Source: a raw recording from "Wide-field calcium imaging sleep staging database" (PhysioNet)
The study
The collection holds wide-field GCaMP recordings of 12 mice at 16.81 Hz, with each 10 s epoch scored by the authors as wake, NREM, REM or artefact. As its name indicates, it is a sleep-staging resource.

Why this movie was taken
It is one recording of many, from live mouse Ms7, not chosen for what it shows and possibly uneventful. The minute was picked to hold a change of state if there was one. The authors scored its six 10 s epochs as NREM, NREM, NREM, awake, NREM, awake. No stimulus is mentioned; the exact genotype is not given. A single greyscale panel shows the whole dorsal cortex, front apparently up. GCaMP reports calcium; single cells are not resolved. Mid-grey is baseline, white +2.1%, black -2.1%; outside the brain is also black. Contrast is fixed within this movie but differs from others. The whole-brain mean appears to have been removed, so shared slow waves are hidden and regions can look opposed. The 504 frames cover 0 to 60 s (about 0.12 s each), each the mean of 2, enlarged 4-fold. Spatial scale not recorded.

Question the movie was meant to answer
How does the spatial pattern of relative cortical calcium signal vary over this minute, and does it differ between epochs scored as NREM and awake?

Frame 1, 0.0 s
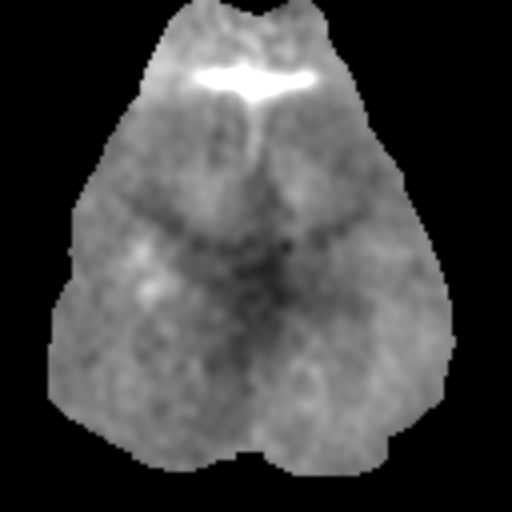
The mouse's dorsal cortex is seen from above, with the olfactory bulbs at the front, then frontal and motor areas, lateral somatosensory areas, midline retrosplenial cortex and visual areas behind. GCaMP brightens when calcium enters active neurons, so each point pools many cells and their processes. In NREM sleep, cortical neurons are known to alternate between firing together (up states) and falling silent (down states), sending slow waves across the cortex; in waking, activity is usually more desynchronised and regional. The recording asks whether regional patterns differ between these states. With the brain mean removed, only departures from the shared rhythm remain.

In this epoch, scored NREM, the midline retrosplenial region lies below the brain average, while a small, sharp-edged lateral patch in one hemisphere lies above it without an equal partner opposite; it could be somatosensory activity or a vessel. Most other cortex is near baseline. The strongest signal, a saturated bar between bulbs and frontal cortex with a tail along the midline, lies where the rostral rhinal veins join the front of the superior sagittal sinus in mice (PMC4466257), so it is probably venous rather than neuronal. The dark arc across mid-cortex bows backward to the midline about where bregma should be, as the coronal suture does, so it is probably bone or a vessel under it. One frame cannot show a slow wave or confirm sleep.

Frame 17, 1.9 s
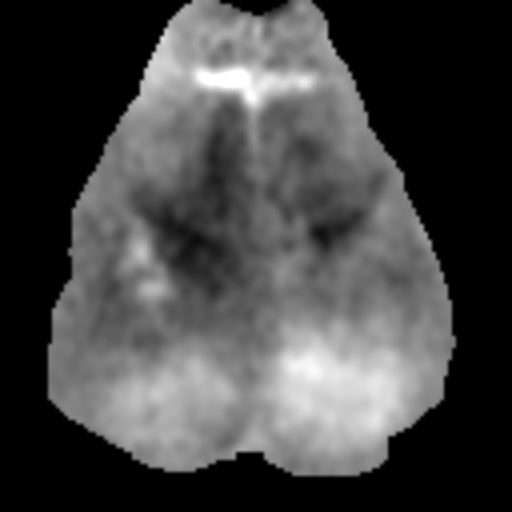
Still within the epoch scored NREM, the cortex switches from one regional pattern to another. For about the first 1.3 s, medial motor and retrosplenial cortex stay below the brain average while anterolateral frontal and motor areas rise above it. By 1.6 s this contrast has largely dissolved, and by 1.9 s visual and neighbouring posterior areas rise in both hemispheres, by about 1.3% in one and half that in the other, while medial frontal and central sensorimotor cortex falls. A change within about 0.6 s suits neuronal calcium better than slower blood-volume change. Probably posterior networks entered an up state while anterior ones were quieter, as in local slow waves, but mean removal could exaggerate the opposition. The posterior signal grows in place, so no front-to-back travel is shown.

The deepest central dip lies on the dark arc seen at the start, so part of it belongs to the suture or vessel there rather than to sensorimotor cortex. The one-sided lateral patch stays exactly in place and brightens as the arc darkens, so it is more likely another fixed vessel or optical feature than the somatosensory activity I suggested. The frontal bar shrinks unevenly, consistent with its vascular reading.

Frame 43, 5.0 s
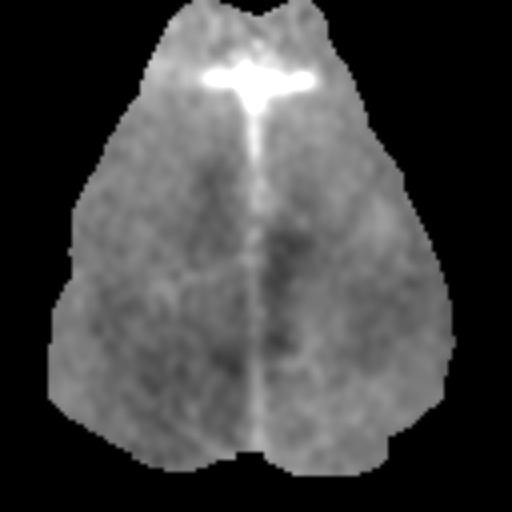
Still in the epoch scored NREM, the posterior cortex loses its raised activity within about a second, and by 3.0 s regional differences are nearly flat, so most areas are following the shared rhythm, whether active or silent. Visual and neighbouring areas then rise again, peaking near 4.4 s, mainly in the hemisphere that was stronger before, while motor cortex falls on both sides, deepest near 4.8 s. By 5.0 s this too has gone, leaving patchy retrosplenial and posterior areas below average. The recurrence suggests repeated, brief local up states, though two episodes do not establish a rhythm.

The sagittal sinus and a branching vein brighten over about 2 s, more gradually than the cortical switches. Less light-absorbing blood could cause this; alternatively, vessels lacking GCaMP would look bright when a falling brain mean is subtracted.

The one-sided lateral patch and the mid-cortical arc fade together by 3.0 s, and the patch returns faintly in the same place. A fixed structure whose contrast changes fits this better than cortical activity.

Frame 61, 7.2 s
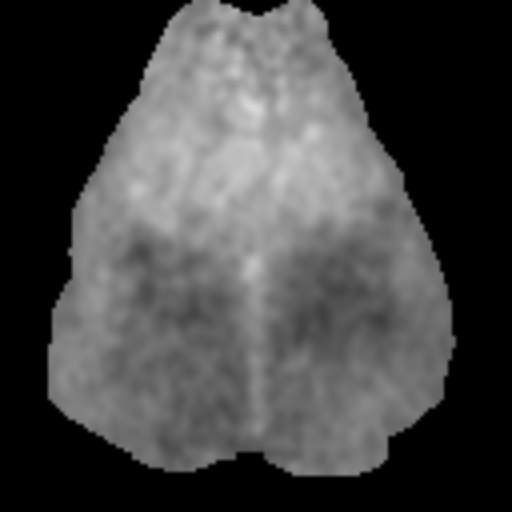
Still in the epoch scored NREM, the cortex passes from a posterior-weighted to an anterior-weighted pattern. At 5.5 s parietal areas beside the midline rise abruptly on both sides while medial motor cortex falls; by 5.7 s the lead has moved back to visual areas, again more strongly in the same hemisphere. At 6.1 s central, probably somatosensory, areas on both sides are modestly raised. Central and parietal areas then fall below average, first deepest in that same hemisphere, and by 7.2 s frontal and motor cortex is raised bilaterally. Different networks probably take the lead in successive active phases, but the intermediate reversal does not show one wave travelling forward.

The first step needs caution. Between 5.4 and 5.5 s the sagittal sinus and a branching vein flip from bright to saturated dark in a single frame, the most abrupt change so far, while the frontal bar stays bright and then fades over about half a second. Blood volume is too slow for that flip, and one subtracted brain mean could not darken the sinus and leave the bar bright. A small movement of the brain or head, perhaps a brief arousal, is likelier and may have added to the parietal rise. The bar therefore cannot be used here to read the hidden brain-wide signal.

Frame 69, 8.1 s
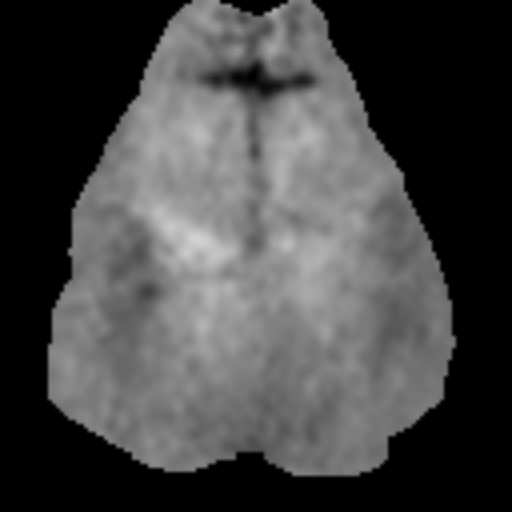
The cortex, still in the epoch scored NREM, gives up its anterior-weighted pattern within about 0.3 s. Medial motor cortex drops to baseline by 7.4 s while lateral frontomotor cortex stays raised in one hemisphere. Parietal areas beside the midline recover from below average to slightly above it, while lateral, probably barrel, cortex stays low on both sides. By 8.0 to 8.1 s probable limb sensorimotor cortex is raised on both sides, by about 0.9% in one and 0.6% in the other, so a local up state has probably recruited these areas. The sharp oblique band within the stronger side follows the mid-cortical arc that was dark earlier, so its shape comes from a suture or vessel and does not trace a path of spreading activity.

The frontal bar flips from bright to saturated dark in about 0.6 s. Mean subtraction would predict this if the hidden brain-wide calcium signal rose in a shared up state, but the posterior sagittal sinus hardly changes. The arc has also turned bright and the one-sided lateral patch dark, the reverse of their start. Fixed structures therefore change contrast together with the bar, which suits local blood changes or slight head or brain movement better than one shared offset.

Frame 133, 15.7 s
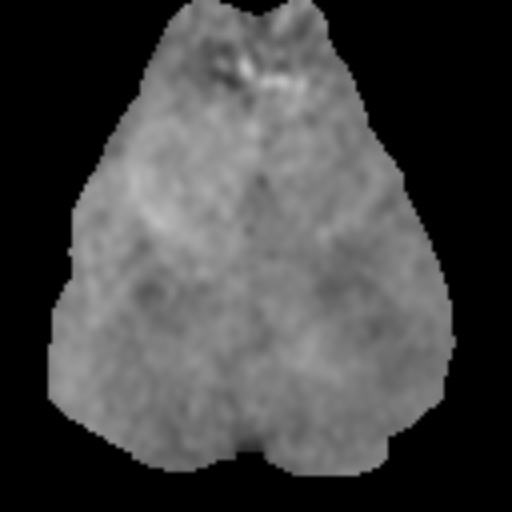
The cortex alternates between motor and parietal networks as it passes into a second epoch scored NREM, with no obvious change in the kind of activity. Medial motor cortex surges on both sides at 8.5 s, by about 1%, and has faded by 9.2 s, when parietal cortex rises mainly in one hemisphere. That parietal area is below average by 10.7 s, when anterolateral frontal and motor cortex is mildly raised on both sides, more strongly at 12.3 s. The clearest sequence follows: the lead passes from medial motor cortex at 13.6 s to limb sensorimotor cortex at 14.0 s, parietal cortex at 14.2 s, stronger in one hemisphere, and visual and retrosplenial areas at 14.6 s. Medial motor cortex then peaks again at 15.0 s and visual areas weakly at 15.3 s. This front-to-back order suits a slow wave recruiting connected areas over about a second, though separate activations in turn would look the same. The paired motor rises suggest callosal or shared thalamic drive.

The front half of the sinus darkens by 14.3 s while its rear hardly changes, so a single subtracted offset does not explain it. At 15.7 s the frontal bar breaks into adjoining bright and dark pieces; slight motion or local blood changes probably contribute.

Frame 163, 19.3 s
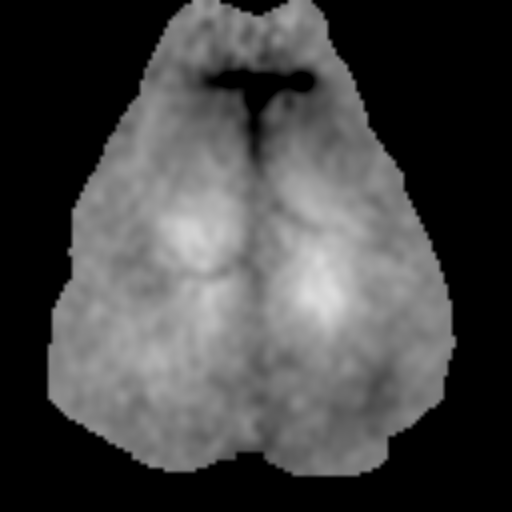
Medial sensorimotor cortex becomes strongly engaged in both hemispheres, a sustained paired rise lasting about a second, while the epoch is still scored NREM. By 17.3 s parietal and visual areas have fallen below average on both sides, and they stay low until 17.9 s. Relative activity then appears beside the midline at 18.1 s and, by 18.4 s, in paired areas of probable limb sensorimotor cortex, reaching about 1.7% in one hemisphere and 1.3% in the other at 19.2 s. The stronger peak sits nearer parietal cortex from 18.4 s onward and stays there, so the hemispheres engage different parts of the strip, with no steady backward spread. A large up state probably recruits these connected areas together. Limb areas also respond to movement, so a brief arousal is possible, but no behaviour is shown.

Sharp arcs brighten along the same mid-cortical line at 16.7 and from 17.4 to 18.0 s, together with the midline; they mark a suture or vessel and are not lateral sensorimotor activity. The sinus then darkens from the front, saturating there, while its rear is still bright at 18.7 s. Increasing, light-absorbing blood volume fits this staggered change better than one subtracted brain-wide offset. Thin dark vessels crossing the active areas agree.

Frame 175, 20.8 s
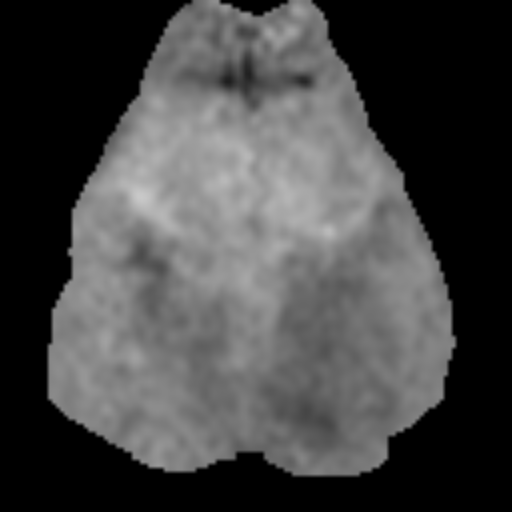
The large paired sensorimotor event moves forward and then ends, as the minute passes into a third epoch scored NREM. Parietal cortex in one hemisphere stays raised until 19.6 s, then drops to or below average by 19.8 s, while probable limb and motor cortex peaks on both sides farther forward. By 20.0 s these peaks have mostly collapsed. Connected areas probably leave a shared up state at different times, parietal before motor. This forward shift takes about half a second and comes only at the end, after peaks that had held their places.

After near-flat contrast at 20.3 s, frontal and motor cortex becomes mildly raised by 20.8 s, and parietal and visual cortex falls, more deeply in one hemisphere. This looks like a weaker, separate regional pattern.

The sinus fades gradually over the interval. The frontal bar outlasts the cortical peaks and breaks up unevenly, so slow blood changes are a likelier cause than a subtracted brain-wide signal alone.

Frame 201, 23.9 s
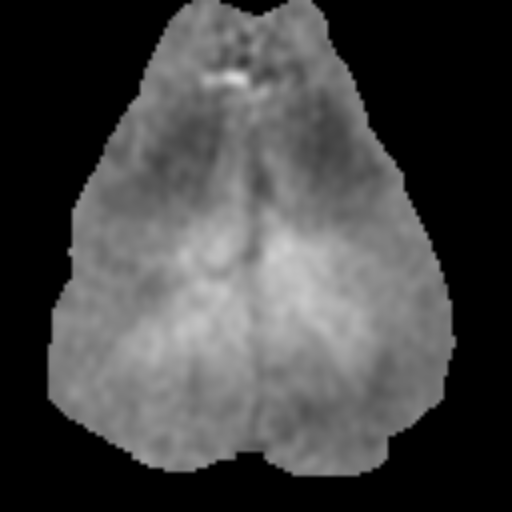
While the epoch is still scored NREM, anterior and posterior networks trade places three times in the balance of activity. The anterior lead of 20.8 s reverses within about 0.3 s: by 21.1 s parietal and visual areas are raised on both sides and frontal motor cortex is below average. Parietal cortex keeps a weak lead, more in one hemisphere, until about 21.6 s. Frontal and lateral motor cortex then rises strongly on both sides from 22.2 to 22.5 s, to about 1.2% in one hemisphere, while retrosplenial, parietal and visual areas fall. After a patchy decline and near-flat contrast at 23.4 s, frontal motor cortex drops bilaterally and medial parietal cortex brightens on both sides by 23.9 s. Successive slow waves probably engage different networks, with callosal or shared thalamic input pairing the hemispheres; mean removal may deepen the opposition. The collapse between the last two patterns argues against one wave simply travelling backward.

The frontal bar brightens between 21.8 and 22.3 s while the rear of the sinus darkens, and at 23.9 s only part of the bar is bright. A shared mean-subtraction offset therefore cannot explain both; local blood changes or slight motion must contribute.

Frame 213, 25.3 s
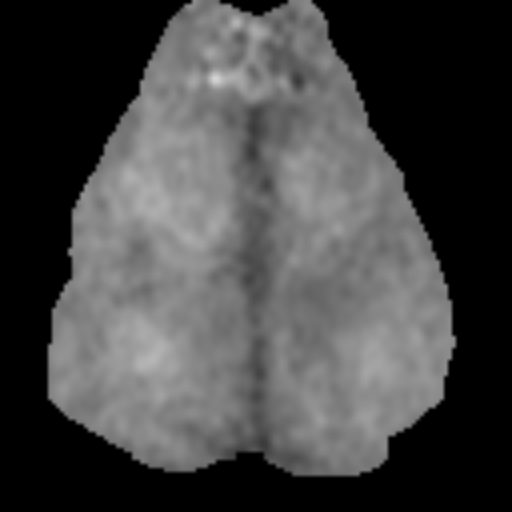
The posterior cortex becomes strongly engaged in both hemispheres while frontal motor cortex falls further behind, still in the third epoch scored NREM. Within about 0.2 s the lead passes from medial parietal cortex to visual areas, most strongly in one hemisphere, and motor cortex reaches its lowest level on both sides at 24.1 s. Probably an up state spreads backward along connected parietal and visual areas, although separate activations could look the same; frontal networks may be silent or merely less active than the mean. My note at 23.9 s doubted backward travel, but this posterior phase is compatible with it.

The contrast then decays to near-flat by 24.8 s. At 25.0 s visual and retrosplenial areas fall below average while parietal cortex is mildly raised, and by 25.3 s only weak lateral patches remain.

The midline darkens and widens over about a second, faster cortical changes notwithstanding. Light-absorbing blood could accumulate after the activity, with low medial cortical activity adding width. The frontal bar stays bright, so a shared mean-subtraction offset again cannot explain both.

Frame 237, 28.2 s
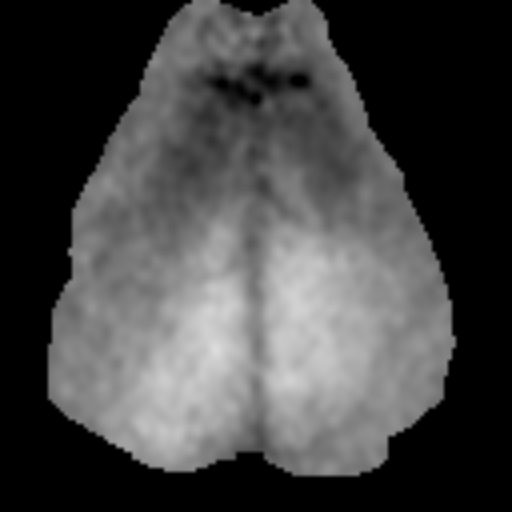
Posterior cortex becomes strongly engaged twice, with a parietal low between, still in the third epoch scored NREM. Visual areas rise on both sides at 25.4 to 25.5 s while medial motor and parietal cortex falls. From 25.6 to 26.5 s parietal areas lie lowest, more deeply in one hemisphere, and lateral cortex is mildly raised; the cortex is nearly flat by 27.5 s. Visual cortex then rises in one hemisphere at 27.8 to 27.9 s, and by 28.0 to 28.2 s parietal and retrosplenial areas join on both sides, reaching about 1%, while frontal motor cortex falls. This lead runs forward, from visual to parietal, the reverse of the order near 24 s. A slow wave can probably start in either area; a one-sided visual onset also suggests a local source that recruits the other hemisphere through the callosum, although separate activations would look similar.

The frontal bar is saturated bright near 26 s, fades by 27.2 s and is dark by 27.7 s. A brain-wide down state giving way to an up state could do this through mean subtraction, but the rear of the sinus does not follow the bar and the bar is in uneven fragments at 28.2 s. Blood-volume change or motion is at least part of it, so whether frontal cortex is silent or merely lagging stays open.

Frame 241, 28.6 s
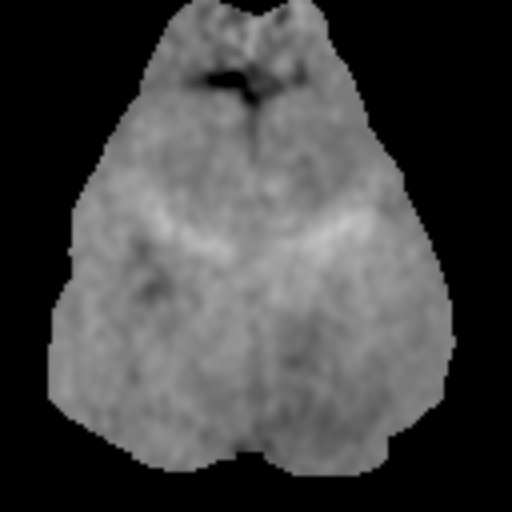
The posterior lead collapses within about 0.1 to 0.2 s and frontal motor cortex loses most of its deficit by 28.4 s, still in the third epoch scored NREM. GCaMP usually dims over a few hundred milliseconds, so so abrupt a loss of contrast probably means that other areas, frontal networks among them, became more active and raised the mean, as well as any posterior decline. However, the midline vessel lightens at the same moment, which a higher mean would not predict, so slight motion or blood change may contribute.

Probable limb sensorimotor cortex then rises on both sides at 28.5 s, as a broad patch stronger in one hemisphere, while medial visual cortex in that hemisphere falls below average. This could be the wave's last phase, carrying the forward shift one step farther. The narrow paired arcs at 28.6 s lie on the same line as the dark arc at the start and the bright arcs near 17.6 s, so they mark a suture or vessel rather than active cortex. The frontal bar darkens unevenly toward one side, which a shared offset cannot explain.

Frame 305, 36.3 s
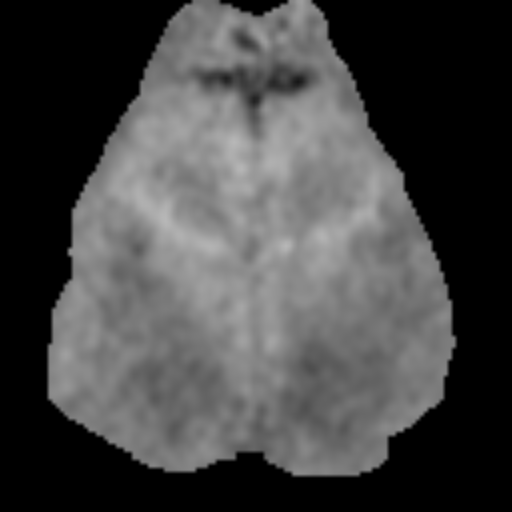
As scoring passes from NREM to awake at 30 s, medial sensorimotor and parietal cortex becomes engaged, while visual areas, averaged over the two hemispheres, stay below the brain mean in every frame from 30.0 to 36.3 s, by about 0.4%. Lateral frontal and motor cortex leads briefly on both sides at 31.5 s. Relative activity then rises in paired areas beside the midline from 31.9 to 33.5 s and shifts toward parietal cortex by 35.0 s, stronger in one hemisphere, before fading. In other mice, movements during waking produce distinct cortical patterns and motor cortex is more active than in sleep (PMC9653484), but no behaviour is shown here, and the similar paired event near 19 s was scored NREM.

A small spot close beside the sinus flickers bright between 34.7 and 35.5 s. It occupies the same point that was dark at 27.3 s, near where a branching vein meets the sinus, so it is probably vascular rather than focal motor activity. The frontal bar is dark from about 32 s, fitting sustained blood volume or a hidden calcium increase. The thin paired arcs return in place, strengthening the suture or vessel reading.

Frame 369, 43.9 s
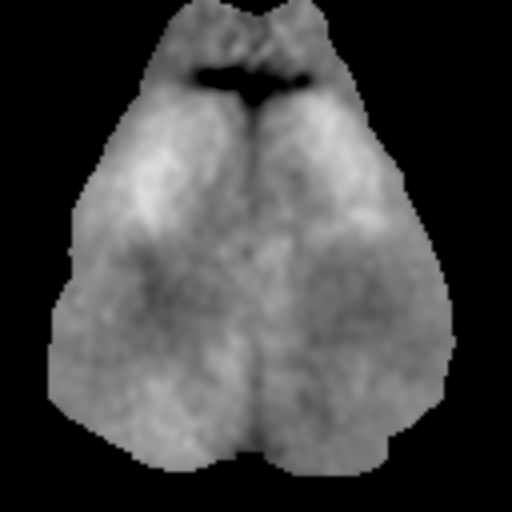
As scoring passes from awake back to NREM at 40 s, the cortex goes from a persistent low in visual areas to larger changes in which region leads. While still scored awake, frontal and motor cortex is raised on both sides from 36.5 to 37.5 s, with parietal and visual areas low. The lead then moves back: limb sensorimotor cortex rises by over 1% on both sides at 38.4 s, and parietal cortex peaks at 38.6 to 38.7 s, with a second surge at 39.6 s. Visual cortex stays below average throughout. The surge resembles the NREM-scored event near 19 s, so it does not by itself distinguish the states; it could be movement-related activity or a local slow wave.

The surge has faded by 40.4 s. Medial motor areas then lead at 41.3 s, limb and parietal cortex at 42.4 s, and anterolateral frontal and motor cortex strongly on both sides from 43.4 to 43.9 s, with visual cortex rising in one hemisphere alongside and parietal areas falling. This recalls 22.3 s and suits returning slow waves that recruit one network after another.

The sinus and a branching vein are dark during the 38.6 s surge, and the frontal bar saturates again at 43.9 s. Added blood volume could do this, as could hidden brain-wide calcium rises acting through mean subtraction.

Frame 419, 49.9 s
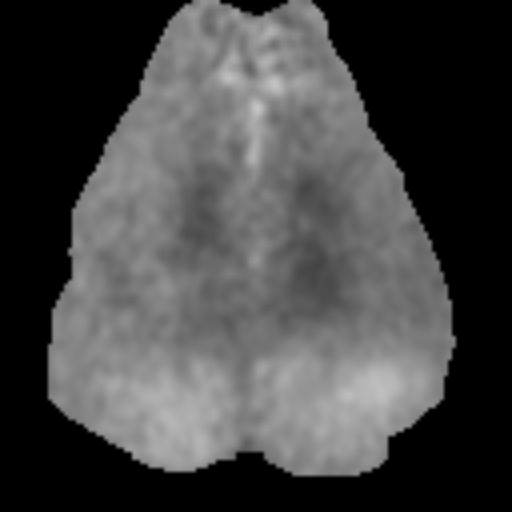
The cortex returns to rapid alternation between anterior and posterior networks, now within the epoch scored NREM. The lead passes from anterolateral frontal cortex to medial motor cortex on both sides at 44.7 s, to limb and parietal cortex in one hemisphere at 45.4 s, and back to medial motor cortex at 46.2 s. Frontal and motor cortex then holds a strong bilateral lead from 47.0 to 47.5 s, with parietal and retrosplenial areas low, and within about 0.3 s gives way to visual cortex at 47.8 s, mainly in the hemisphere opposite the one favoured in the first seconds. Frontal cortex leads again at 48.8 s and at 49.5 s, when parietal cortex falls by about 1%, and visual cortex takes over on both sides by 49.9 s. Successive slow waves probably recruit different networks. The switches are faster than GCaMP usually decays, so areas joining and raising the hidden mean probably contribute. Visual areas stayed low throughout the previous awake epoch, so these swings are a possible state difference, but one short comparison cannot establish it.

The frontal bar weakens unevenly over several seconds, suggesting blood-volume change, and by 49.9 s has briefly brightened with the anterior sinus. Visual cortex might then be staying active longer than other areas, or simply be less suppressed.

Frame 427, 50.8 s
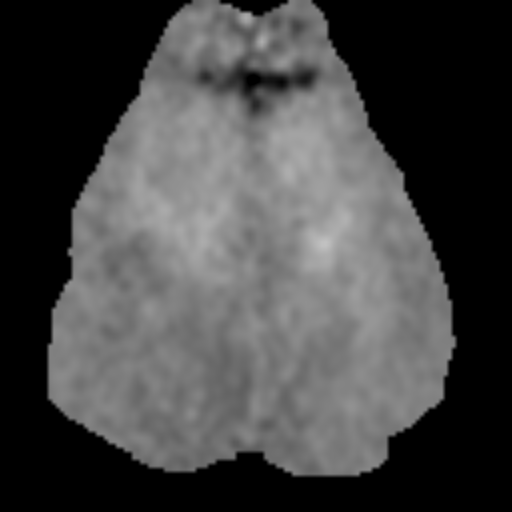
As scoring passes from NREM to awake at 50 s, the cortex passes quickly through several patterns and visual areas briefly regain their lead. Visual cortex is raised until 50.0 s but loses its lead by 50.1 s, when frontal and motor cortex is raised on both sides and parietal cortex is low, more deeply in one hemisphere. Visual and posterolateral areas return at 50.5 s, weakly, by about 0.35%, before medial motor and then limb sensorimotor areas rise on both sides by 50.8 s. The first loss takes a single frame, faster than GCaMP usually decays, so other areas probably became active and raised the hidden mean, or the head moved slightly, perhaps at an arousal.

The frontal bar is dim while the sinus is bright at 50.2 to 50.3 s, which no shared offset explains. The bar darkens strongly by 50.8 s while the sinus falls only to baseline. The brief return of visual activity falls within the epoch scored awake, but the label covers a whole epoch, so it cannot time the awakening; the mouse may still have been asleep for these first moments.

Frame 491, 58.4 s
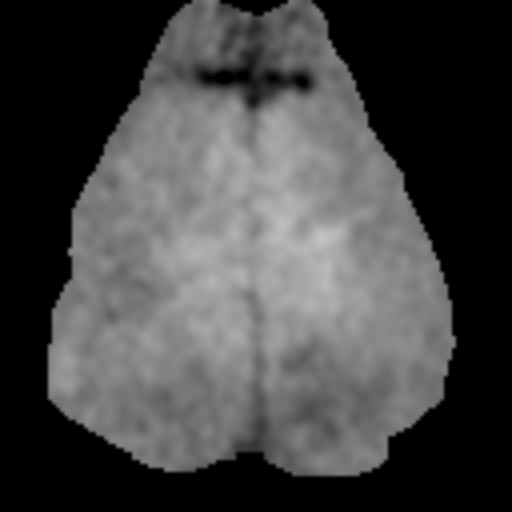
The cortex moves from brief alternations to a prolonged frontal and motor lead in the epoch scored awake. Lateral frontal and motor cortex is raised on both sides near 51 s and again near 51.7 s, and parietal and medial sensorimotor areas take over at 52.1 s. Frontal motor cortex is then above average from 53.3 to 57.9 s, while visual cortex stays low, more deeply in one hemisphere. At 58.0 to 58.2 s parietal and limb sensorimotor cortex rises by up to 0.8% on both sides and lateral frontal cortex falls below average, and by 58.4 s this lead is fading. In other mice, motor cortex is more active in wakefulness than in sleep (PMC9653484), so the long lead is probably arousal- or movement-related, though no behaviour is shown. Visual areas do not lead at any time here, which modestly strengthens the possible state difference.

The sharp arcs meet near the midline and stay in place for about 4 s, on the line seen since the start, so part of the apparent frontal lead comes from a suture or vessel. A bright spot beside the sinus at 53.5 to 54.4 s matches the one at 35 s, again favouring a vessel. The frontal bar is weak at 54.6 s but saturated dark by 55.9 s, consistent with delayed blood-volume growth or a hidden calcium rise.

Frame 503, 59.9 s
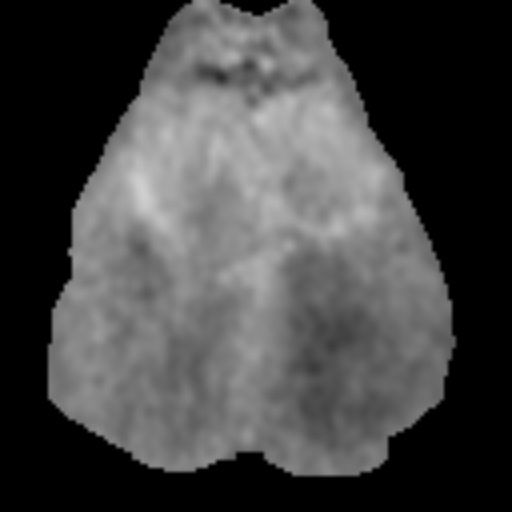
The cortex returns to an anterior lead as the minute ends in the epoch scored awake. The weak sensorimotor and parietal lead is nearly flat by 58.7 s. Visual cortex then falls further below average, more deeply in one hemisphere, while lateral frontomotor and probably anterior sensory areas rise on both sides, strongest at 59.6 s, when they reach about 1%. Parietal cortex in the more suppressed hemisphere joins the posterior low from 59.2 s. Waking face or limb movement could recruit the frontal areas, but no behaviour is shown, and the NREM-scored pattern at 22.3 s was similar. Apart from the first half second after 50 s, visual areas have not led in either awake epoch, so that remains the better, though tentative, state difference.

The frontal bar fades overall, with a brief re-darkening near the 59.6 s peak, while the front of the midline sinus stays brighter than average. Their opposite signs argue against one subtracted brain mean, so blood volume or slight movement is likelier. The sharp arcs persist as the broad signal weakens, again fitting vessels or sutures.

